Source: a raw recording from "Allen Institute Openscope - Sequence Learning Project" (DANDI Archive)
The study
Head-fixed mice on a running wheel passively watch three 2 s natural movie clips (A, B, C; greyscale close-ups of mice and surroundings) while two-photon imaging covers four visual cortical areas at two depths each. Training repeats A-B-C for 50 min, then gives 20 min of random order. The collection asks whether neurons come to predict a learned sequence, and whether this is common to several areas.

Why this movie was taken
It samples the random-order part of a training session, 65 min in, after 500 A-B-C repeats (one earlier training session on record). Awake female mouse 677038, 103 days, Cux2-CreERT2;Camk2a-tTA;Ai93; area LM, 173 µm deep. GCaMP6f in upper-layer excitatory neurons brightens when a cell fires. Left: fluorescence. Right: same field, dF/F against each pixel's median in this clip, 0 to +27%; flickering speckle is noise. 142 frames, about 0.42 s apart (4 raw frames averaged), 1.2 µm pixels, motion-corrected, smoothed. Running speed 0 throughout. Onsets (s): A 2.7, 10.8, 12.8, 24.8, 36.8, 42.8; B -1.3, 4.7, 16.8, 22.8, 28.8, 58.8; C 18.8, 20.8, 32.8, 40.8, 46.8, 48.8, 50.8, 54.8, 56.8; grey 0.7, 6.8, 8.8, 14.8, 26.8, 30.8, 34.8, 38.8, 44.8, 52.8.

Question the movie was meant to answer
Which cells, if any, change in brightness, when, and is there any relation to the clips or grey screen?

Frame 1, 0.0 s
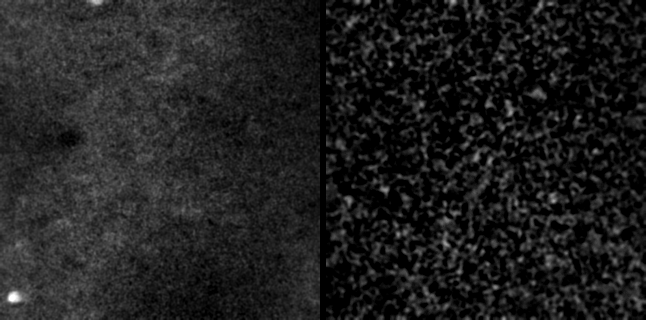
This is upper-layer cortex in the lateromedial visual area (LM), where Cux2-lineage excitatory neurons receive input from primary visual cortex and local neighbours and pass it to other visual areas. When one of these cells fires, calcium enters through voltage-gated channels, binds GCaMP6f and brightens it; the signal rises within tens of milliseconds and fades over several hundred, so each 0.42 s frame blurs individual spikes into bursts. In other work, upper-layer visual neurons fire sparsely, and familiar images evoke lower overall excitatory activity than novel ones [PMC7043888]. After 500 A-B-C repeats the order is now random, so a cell could follow one clip's content, respond to grey, or signal a broken expectation; a single minute gives few trials to separate these.

The mouse is still, and clip B has been on for 1.3 s. The network looks quiet: a diffuse glow, probably from intermingled dendrites and axons, fills the field, and no soma rises clearly above the noise. The two compact bright bodies at the field's margins show no matching dF/F rise, so their brightness is standing, perhaps from high indicator load or unhealthy, calcium-filled cells. The dark gap is probably a blood vessel, which carries no indicator and so can later serve as a check on whether a field-wide change comes from the tissue.

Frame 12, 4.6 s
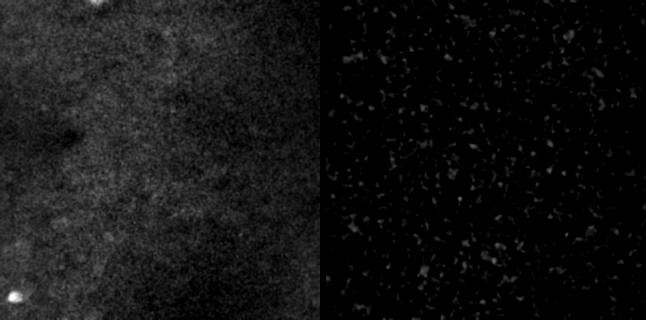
LM excitatory cells fire in brief, sparse bursts, with different cells lighting up at different times. Right around the change from B to grey (0.8 s), about four separated spots brighten modestly, then are gone by 1.7 s; calcium lag means this could be a late response to B or one to the screen change. One soma brightens modestly late in the grey (2.1 s).

Clip A then recruits cells in succession. At 3.4 s, 0.7 s in, a small spot brightens strongly and a body cut by the field's edge more weakly. Both have faded by 3.8 s, when another group appears, led by one soma that shows as a ring, as expected for GCaMP6f kept out of the nucleus. That soma stays bright at 4.2 s, when further weak partners have joined, and is almost back at baseline by 4.6 s. Such a handover fits cells driven by successive images, but one trial cannot exclude spontaneous firing.

The whole field dims between 3.8 and 4.6 s. The fall is larger in bright tissue but also occurs inside the vessel, where there is no indicator, so it probably mixes quieter neuropil with a change in stray light from the screen.

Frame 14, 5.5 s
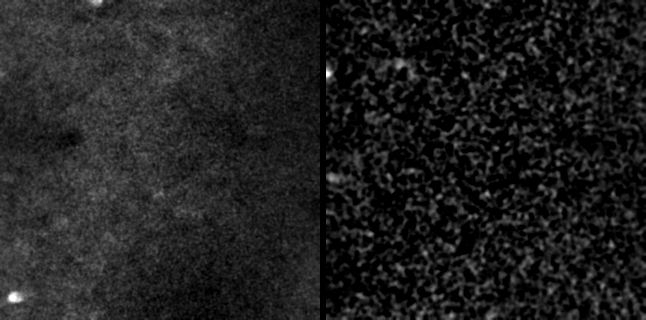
Upper-layer LM cells give only a weak, scattered response, if any, as clip B follows clip A, which here happens to be the trained order. At 5.0 s, 0.3 s into B, no soma rises convincingly above the noise. By 5.5 s, two or three small patches near one side of the field brighten, the strongest cut off by the field's edge. These may be somata or dendrites that fired early in B, but they are small, and the edge patch could come from imperfect motion correction.

The background glow, low at 4.6 and 5.0 s, returns across the whole field by 5.5 s. Pooled input to dendrites and axons would brighten indicator-rich tissue most, yet the rise is about equal in bright tissue, dim tissue and the vessel, so stray light from B's brighter images is the likelier source. The strong A-period soma stays silent, so this transition alone did not make it fire again.

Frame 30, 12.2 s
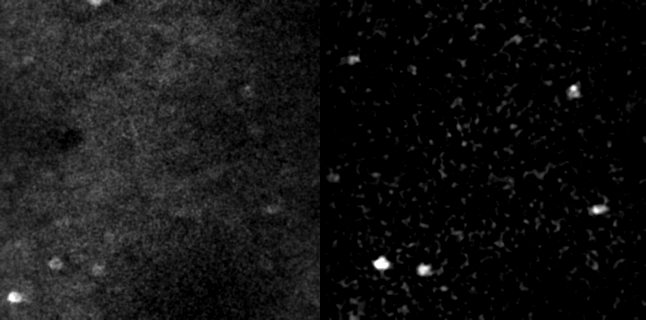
Clip A again recruits upper-layer LM cells in succession, and several are the same cells as before. At 11.3 s, 0.5 s into A, the edge body that rose early in the first A brightens with a soma lower in the field. By 11.8 s three other somata dominate. At 12.2 s, 1.4 s in, about four somata are clear and a fifth is faint: the strong ring-shaped soma of the first A has fired again at a similar moment, as has one of its distant partners. Matching cells at matching times make drive by particular images in A likelier than chance, though this is only the second trial.

Other cells fire before this. One spot is clear 1.2 s into B (5.9 s), and several brighten weakly late in B (6.3 to 6.7 s), one clearly. The soma that rose in the earlier grey then fires from 7.1 s, peaks strongly at 7.6 s and fades by 8.4 s, so it has now fired in grey twice. It may answer the end of B or fire spontaneously. A different soma flashes at 8.0 s; the second grey period is quiet.

The glow dims again at 12.2 s, about equally everywhere, as expected if A's later images are darker and less screen light leaks in.

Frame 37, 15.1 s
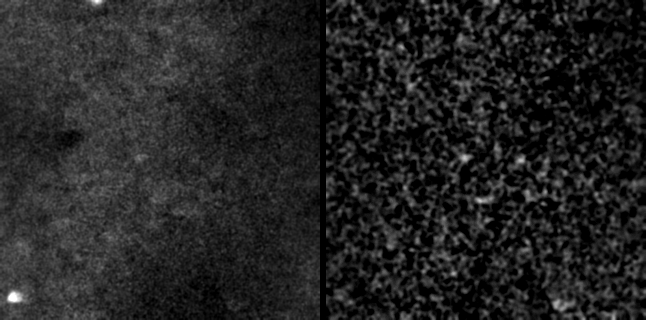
Several upper-layer LM cells fire again at the same points in clip A, which strengthens the case for content-locked responses. The group active 1.4 s into the last A fades over 12.6 s, as GCaMP6f decay predicts, and is gone by 13.0 s, just after A restarts. At 13.4 s, 0.6 s into this A, the edge body and lower soma that opened the previous A return, with weaker partners. By 13.9 s the ring-shaped soma is strongest, and at 14.3 s, 1.5 s in, it and three other somata from the last A are bright in the same places. Their strengths shift between trials: the previous leader is now weaker and the ring-shaped soma stronger, a fifth stays silent, and two more join, one lasting to 14.7 s.

The first of these A's followed grey and the second followed A, so images in the clip probably drive the cells more than surprise or position in the order. Clips B and C must show whether they are selective.

The glow is low at 14.3 s, then brightens at 15.1 s, 0.3 s into grey, by similar amounts in bright and dim tissue and nearly as much in the vessel. That fits stray light from a grey screen brighter than A's last images. Spots there are too weak to call grey responses.

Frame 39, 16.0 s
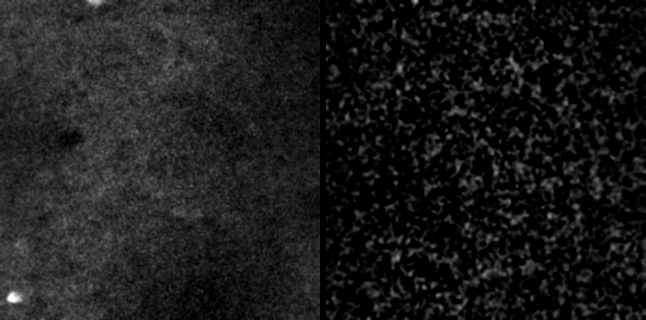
LM's upper layer falls quiet as grey continues, and the cells that fired late in both A clips show no clear further rise, as expected if they need an image in A to drive them. The few small spots seen just after grey began are gone by 15.6 s, so any firing there was weak and brief, or it was noise. One soma-sized patch is more credible: it is barely raised at 15.1 s, brightest at 15.6 s (0.8 s into grey) and gone by 16.0 s, a course that fits a small GCaMP6f transient. A single occurrence cannot separate an offset response from spontaneous firing.

The background glow subsides step by step while the screen stays grey. A constant screen cannot leak less light, and this fall is about twice as large in bright tissue as in dim tissue or the vessel, so quieter neuropil is a reasonable cause. It need not share a source with the more even brightening at grey onset, where stray light remains likely.

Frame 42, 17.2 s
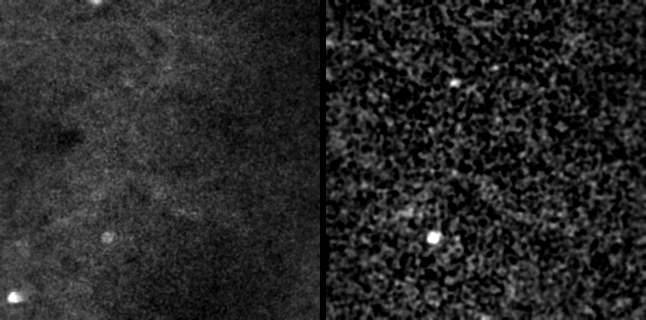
One upper-layer LM cell fires strongly just after clip B replaces grey: by 17.2 s, 0.4 s into B, a soma silent at 16.8 s stands out in both fluorescence and dF/F. Its faintly darker centre fits nucleus-excluded GCaMP6f, and the sudden rise suggests a short burst of spikes. This is the cell that joined late in the last A and outlasted its partners at 14.7 s, so it is not driven by B alone. A second, smaller spot brightens with it. The timing fits a response to B's first images, but this soma was silent early in the previous B, so it may depend on what came before, respond unreliably or have fired spontaneously.

Two other spots, one near the side margin and one at the lower edge, brighten at 16.8 s and fade by 17.2 s. They are probably too early to be driven by B, so late-grey spontaneous firing is likelier.

The glow is low at B's onset, then brightens field-wide. Bright tissue rises most, but the vessel rises too, so stray light from B's images probably adds to any neuropil response.

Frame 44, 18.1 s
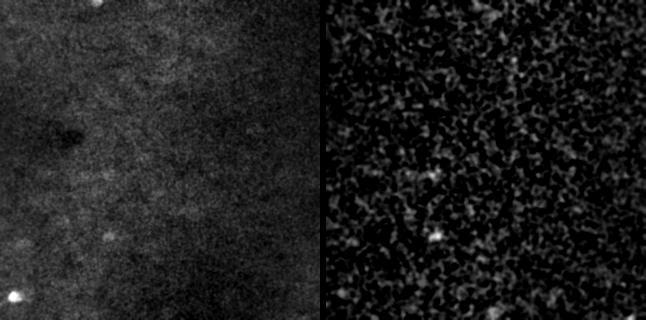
The upper-layer LM cell that fired just after B began is now clearing its calcium, and no comparable group of cells joins it. Its GCaMP6f signal weakens from 17.2 s through 17.7 s but is still visible at 18.1 s, 1.3 s into B. That tail fits a strong early burst with decay, perhaps prolonged by a few later spikes. The smaller spot that rose with it is gone by 17.7 s, so it was a weaker burst or noise. One faint patch at the lower edge lasts through 17.7 and 18.1 s and may be a modest somatic response; other faint patches appear in single frames only.

At nearly this point in both recent A clips, four or more somata lit up together. Their absence here hints that mid-clip firing depends on A's content, though B is not over.

The neuropil dims again by 18.1 s, so late-clip dimming is not unique to A. The streaks seen at 17.2 s have faded too, keeping a slight focal shift possible.

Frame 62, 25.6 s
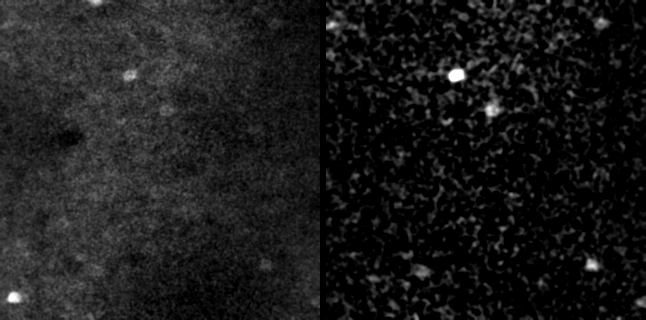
LM keeps firing sparsely, with different small sets of cells in each clip, and clip A now calls back cells from its earlier trials. Two small bodies brighten as B ends (18.5 s). Late in the first C (20.6 s), a soma, a weaker neighbour and a strong body cut by the field edge light up; in the second C the edge body and first soma do not return and the neighbour rises only weakly (22.7 s). One soma brightens 0.3 s into B (23.1 s). Late in B (24.4 s), a soma that also rose at this phase of the B before grey (6.3 s) brightens with a faint companion, a first hint of a B-preferring cell. Another soma rises as B ends (24.8 s).

The cell that fired early in the last B shows no rise at 23.1 or 24.4 s, so it is unreliable, was spontaneously active, or needs a particular context; this B followed C.

By 25.6 s, 0.8 s into A, one soma fires strongly with two clear and several faint partners. The leader and its upper neighbour are somata that fired 1.0 s into A at 11.8 s, and the lower one opened earlier A's, so the response is recurring, now after B rather than grey or A.

The glow is bright at the onset of the second C and in early B, and low late in both clips, by similar amounts in tissue and vessel, which favours stray light that follows each clip's brightness.

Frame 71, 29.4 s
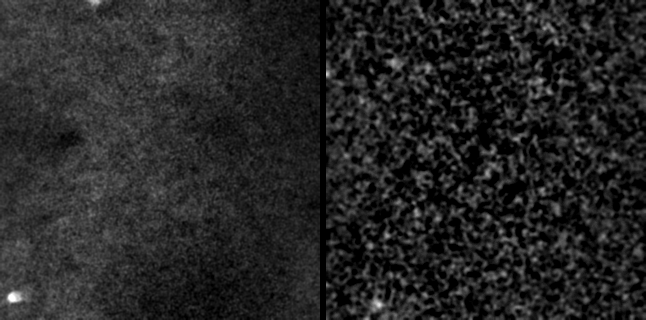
LM's upper layer passes activity from one small set of cells to another within a single clip A. The strong soma at 0.8 s into A has nearly lost its signal by 26.1 s, as GCaMP6f allows after a short burst. By then, 1.3 s into A, two different somata fire strongly, one a clear nucleus-excluded ring, with several fainter partners. Both are cells that fired at this phase of the three earlier A's, so the order of activation, and not just the timing, repeats. That fits cells tuned to successive images. By 26.9 s, just after grey begins, those two have faded and one weaker patch and an edge spot are raised, probably late-A firing.

Sustained grey then drives no visible firing from 27.7 to 28.6 s. At 29.4 s, 0.6 s into B, no soma fires strongly. This B followed grey, as at 17.2 s, so needing grey beforehand no longer explains that cell; unreliable or spontaneous firing is likelier.

The background brightens field-wide in B once more, equally in the vessel, which fits stray screen light better than neuropil input.

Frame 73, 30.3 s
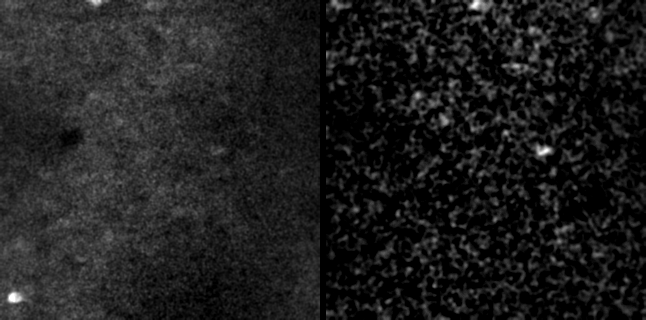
Late in clip B, LM's upper layer reactivates a cell that favours this moment of the clip. At 29.8 s, 1.0 s into B, a soma cut by the field's edge brightens, its faint ring fitting nucleus-excluded GCaMP6f, and a broader, soma-sized patch nearby rises weakly. By 30.3 s the patch is gone, the edge cell stays raised, and a compact, elongated spot absent at 29.8 s appears strongly in both dF/F and fluorescence. It could be a soma clipped by the focal plane or a stretch of dendrite. It lies where a cell lit up about 1.6 s into two earlier B clips (6.3 and 24.4 s), though not in the B at 16.8 s, so it is probably driven by a late-B image on most trials. A thinner streak and two faint spots rise with it, close to noise.

The sequence resembles the handover seen within A, so cells may follow successive images in B too.

The glow is falling again by 30.3 s, as it did late in the previous two B clips.

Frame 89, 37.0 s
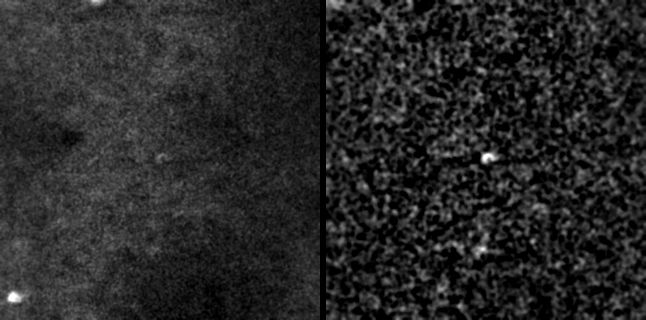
LM's upper layer is sparse but not silent through two grey periods and the clip C between them. Two faint somata mark the end of B (30.7 s), and all is quiet by 31.5 s. At 32.4 s, 1.6 s into grey, a soma-sized patch brightens beside one of the standing-bright bodies and grows stronger by 32.8 s, as C starts. A patch there also rose early in the B at 22.8 s, so spontaneous firing is likeliest. No soma responds 0.8 s into C, but one soma next to the vessel fires clearly as C ends (34.5 s). Then, 0.5 s into the next grey (35.3 s), another soma flashes with a short, dendrite-like streak beneath it; late C or the screen change could have driven it.

At 36.6 s two somata in mid-field brighten at the very end of grey. One is still strong at 37.0 s, 0.2 s into A, as a nucleus-excluded ring. Its rise spans the change to A, so it probably began firing in late grey, unless frame averaging caught A's first images. The late-C trio of 20.6 s stays silent here.

The glow is low as C ends and bright at A's onset. It rises with smaller steps in the vessel than in tissue, so stray light may add to some neuropil response.

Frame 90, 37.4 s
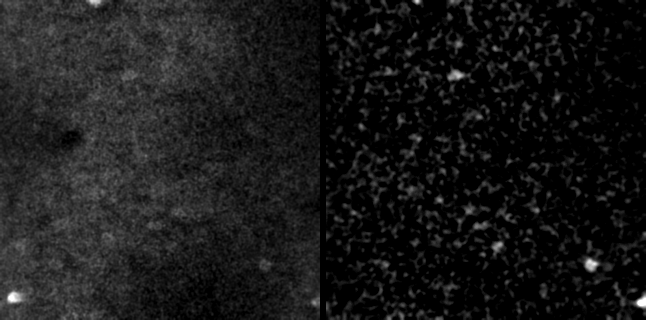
Early images in clip A again recruit the cells that opened earlier A clips. The soma active at 37.0 s is back in the noise by 37.4 s, 0.6 s into A, so it fired only briefly. Three well-separated bodies are now raised: a soma in the lower part of the field, a cell cut by the nearby side edge, which is the strongest, and a broader, weaker patch far from both. All three also show in fluorescence. The lower soma and the edge cell are those that brightened 0.5 to 0.6 s into A at 11.3 and 13.4 s, and a fainter spot has also appeared at this phase before. The patch sits on the soma that led at 25.6 s, which usually fires a little later. Return of the edge cell together with interior somata makes imperfect motion correction an unlikely cause.

This A followed grey, as the first two did, yet the same cells opened the A that followed A, so the preceding stimulus matters less than the clip's content.

The background dims by the same amount in bright tissue, dim tissue and vessel within 0.6 s of onset, which fits A's images darkening and less stray light.

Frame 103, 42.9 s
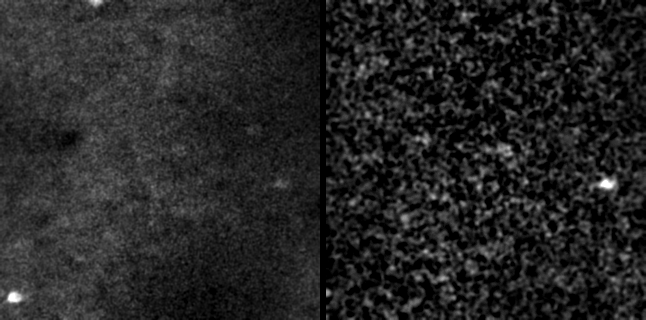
Clip A's sequence runs on but its late members nearly fail this time. At 37.8 s, 1.0 s into A, the soma that usually leads at this phase is bright, the edge cell is fading, and a soma next to the vessel and a few weaker ones join. By 38.2 s, 1.4 s in, only a faint patch remains: the ring-shaped soma and the others that fired late in all four earlier A's are barely above noise. So the early and middle parts of the response held while the late part was weak, as when response strength varies but timing does not.

A small spot brightens 0.3 s into grey (39.1 s), probably from late-A firing or a screen change, then late grey is silent. In C, at 41.6 s, 0.8 s in, one soma fires strongly and is nearly gone by 42.0 s; a fainter ring-shaped soma near the lower standing-bright body rises with it.

At 42.9 s, another soma, absent at 42.4 s, fires strongly. Only 0.1 s into A, it more likely responds to late C or fires spontaneously, although frame averaging could include a very early A response.

The glow again dims late in clips and is bright at A's start. A rise this prompt, also present in the vessel, fits stray screen light.

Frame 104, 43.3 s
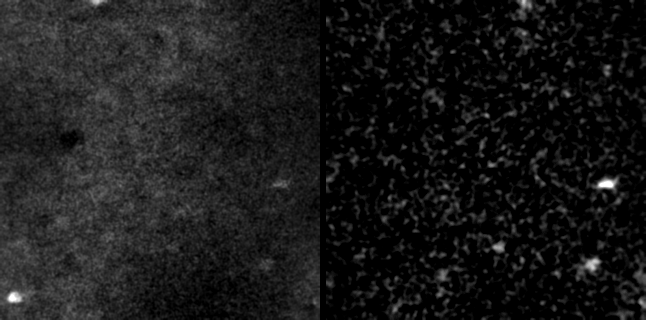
LM's upper layer recruits its usual early cells as clip A proceeds, while the soma that lit up at its onset stays active. At 43.3 s, 0.5 s into A, that soma is at least as bright as at 42.9 s, so it probably kept firing into A. It was silent in all five earlier A clips, however, so firing that began in late C or spontaneously is more likely than a regular A response.

A second soma lower in the same part of the field rises clearly in dF/F and faintly in fluorescence, with a smaller, weaker spot nearby. Both have risen at this phase of earlier A clips, so they follow A's early images. The edge cell that accompanies them is only weakly raised so far. Other faint patches are less certain.

This is the first A in the clip to follow C, the trained order, and so far its early cells look much as they did after grey or A.

The background dims about equally in tissue and vessel, as just after the last A onset, consistent with less stray light from A's images.

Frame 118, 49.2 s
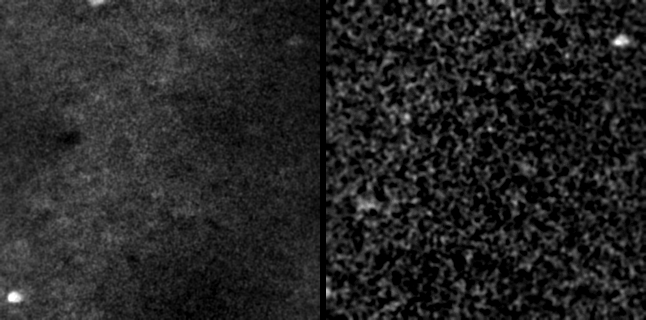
LM's upper layer gives its strongest A response so far, in the same order as before. At 43.7 s, 0.9 s into A, the edge cell, the usual middle-phase leader and its neighbour fire strongly with several partners. At 44.1 s they have faded and five other somata are clear, among them the ring-shaped late-A cell. All have fired in earlier A clips. This is the only A here that follows C, the trained order, but one trial cannot tie its strength to expectation.

By 45.4 s, in grey, all are silent. One soma above a standing-bright body fires at 46.2 and 46.7 s, late in grey. It lies about 30 µm from the cell active late in an earlier grey, so it is a different neuron, probably firing spontaneously.

C now recruits recurring cells. One soma fires 0.7 s into the first C (47.5 s), as in the C at 20.8 s. At 48.3 and 48.8 s the late-C soma and edge body of 20.6 s return, with the weaker neighbour faint. Another soma, barely raised 0.3 s into the first C, is strong 0.4 s into the second; it rose faintly at this phase of earlier C's, so it may prefer C's first images.

The glow rises in constant grey (46.2 s), in bright tissue but hardly in the vessel, so this rise is probably neuropil.

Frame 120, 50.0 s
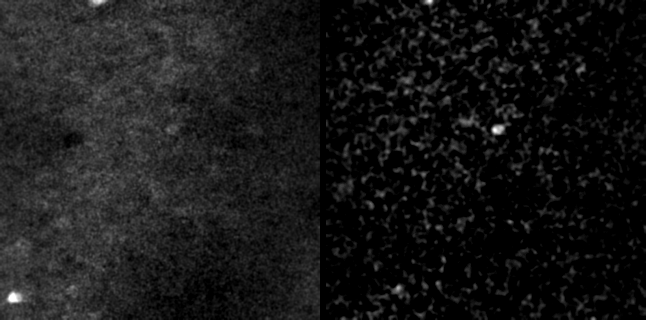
LM's upper layer hands sparse firing quickly from cell to cell within clip C, as it did in A. The soma that was strong 0.4 s into C has lost its signal by 49.6 s. Two others have appeared by then, 0.8 s into C: a strong one near the lower standing-bright body, with a nucleus-excluded ring, and a smaller one toward the far side. By 50.0 s the ring cell is only a faint remnant, the smaller one is gone, and a new soma near mid-field is raised. Falls within a single frame suggest only a few spikes per cell.

Such a sequence could come from cells tuned to successive images in C. The ring cell supports this, since it also rose, more weakly, 0.8 s into the C at 40.8 s. It did not do so in the C at 32.8 s and hardly at all in the previous C, so its response skips trials. The mid-field soma is less tied to C: a spot in the same place rose late in A at 12.6 s.

The background dims at 50.0 s, continuing its late-clip pattern.

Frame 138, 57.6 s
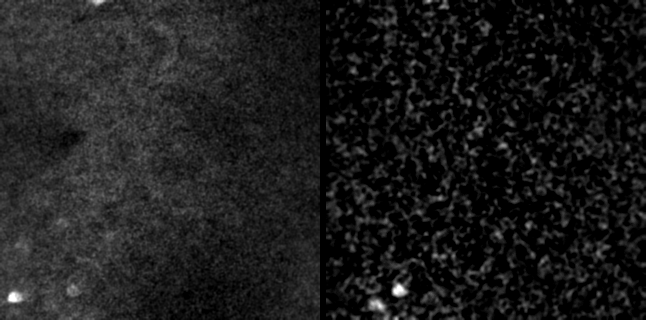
Clip C now shows two recurring responses, an early cell and a late group. The ring-shaped soma near the lower standing-bright body fires 0.5 to 1.3 s into the C at 50.8 s and again 0.8 s into the C at 56.8 s (57.6 s), the phase at which it fired at 49.6 s. It stays at most faint through the C between them, so it prefers C's early-to-mid images but skips trials. A neighbour below it also begins to rise at 57.6 s.

The late group is the soma and edge body of 20.6 and 48.8 s, joined by their neighbour. They glow weakly as the C of 48.8 s ends, return clearly at 52.5 s with two less regular somata, are silent at 56.3 s, then fire again at 56.7 s, 1.9 s into C. Late-C images therefore drive the same cells in most, though not all, C clips, whether grey, B or C came before.

In grey, the soma that fired at 2.1 and 7.6 s flashes strongly at 53.4 s, 0.6 s in, and is gone by 53.8 s. Its bursts all fall in grey after a clip ends, so it may respond to some clip offsets. One other soma flashes 0.7 s into C (55.5 s).

The background again dims late in C, in the vessel as well as the tissue.

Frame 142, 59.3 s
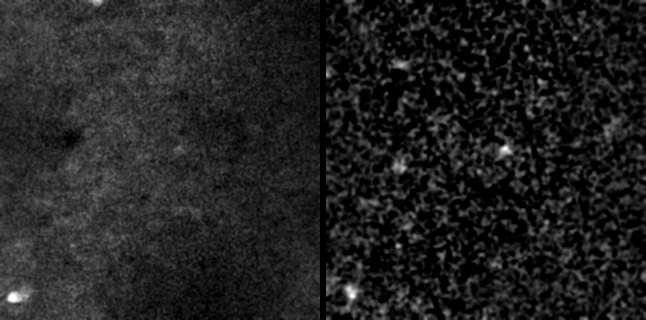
LM's upper layer moves from its early-C cell to the recurring late-C group. The ring-shaped soma is only a faint remnant by 58.0 s, 1.2 s into C, and gone by 58.4 s, a brief response that fits its early-to-mid-C preference; its lower neighbour peaks one frame later, at 58.0 s, and then fades. At 58.4 s the late-C soma and its neighbour begin to rise and the body cut by the side edge is bright. By 58.8 s both somata are strong and a mid-field cell has joined. B starts only then, so late C images probably drove them. These are the same soma, neighbour and edge body that fired at 20.6, 52.5 and 56.7 s, and their agreement makes edge motion an unlikely cause.

At 59.3 s, 0.5 s into B, the mid-field cell keeps a clear signal and the late-C cells are nearly gone. A weak patch appears, and a soma fires right beside the lower standing-bright body. It lies where a cell fired late in grey at 32.4 s and early in B at 23.5 s, so it is not grey-specific; it is not the cell of 46.2 s. The glow dims late in C and brightens with B, as before.

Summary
LM's upper layer answers the clips with sparse, brief bursts in small sets of excitatory cells, and many are the same cells at the same moment of a clip. Calcium entering during bursts brightens GCaMP6f for one to three frames. Clip A recruits the clearest sequence: an edge body and a lower soma at about 0.5 to 0.7 s, another pair of somata near 1.0 s, then a ring-shaped soma and several others at 1.1 to 1.5 s. It recurs in all six A clips with varying strength, strongest at 43.7–44.1 s and weak in its late part at 37.8–38.2 s. Late C repeatedly recruits a soma, its neighbour and an edge body (20.6, 48.8, 52.5, 56.7, 58.8 s), and a ring-shaped soma fires near 0.8 s into some C clips (weakly at 41.6 s, strongly at 49.6, 51.7 and 57.6 s). B recruits fewer cells. Grey is mostly quiet, with occasional single cells. The background glow also follows the clips, but much of that change is probably stray screen light. The mouse never ran, so locomotion cannot explain these changes.

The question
Answered for the clips, though not for prediction. At least seven cells fired in four or five of the six A clips, at consistent phases, and in none of the other 25 presentations. The late-C edge body responded in six of nine C clips and its two companions in five each, with only a brief tail into the next stimulus. The early-C ring soma responded in four of nine and in no other stimulus. One cell fired about 1.5 s into three B clips (6.3, 24.4, 30.3 s) of the five whose late part was recorded, and in nothing else. The strong early-B soma at 17.2 s did not repeat in B and had also fired in A. No cell followed grey reliably, but one soma fired in three grey periods (2.1, 7.6, 53.4 s) and never in a clip. A cells responded after grey, A, B or C, and late-C cells after grey, B or C, so clip content predicts their firing better than what came before. Order was not varied enough here to judge prediction or violation of the learned sequence.

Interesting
Cells hand over in a fixed order within A (for example 11.3–12.2, 13.4–14.3, 25.2–26.1, 43.3–44.1 s). I am confident of the order, since identities repeat, and less sure of its cause: cells may follow successive images, or local circuits may help generate the sequence. Compare normal, frame-shuffled and reversed clips.

Timing holds while strength varies. The late-A cells nearly failed together at 38.2 s although the early ones fired normally, and the strongest A response followed C, the trained order, on its only such trial. In V1, too, firing episodes within a natural movie keep their timing across weeks while their gain changes [PMC8397750]. Arousal, network state or expectation could set the gain; I have low confidence in any of these. Test whether gain is shared across cells, follows pupil size, and depends on the preceding clip over many trials.

The glow has two components. Each clip has its own time course (A brightest at onset, B rising at 0.4 to 1.2 s, C falling after about 0.8 s), and on average these changes are nearly equal in bright tissue, dim tissue and the vessel. Fluctuations in constant grey instead grow with tissue brightness and are small in the vessel. I am fairly sure the first is largely stray screen light and the second mainly neuropil or laser power. Recording with the laser off would settle the first.

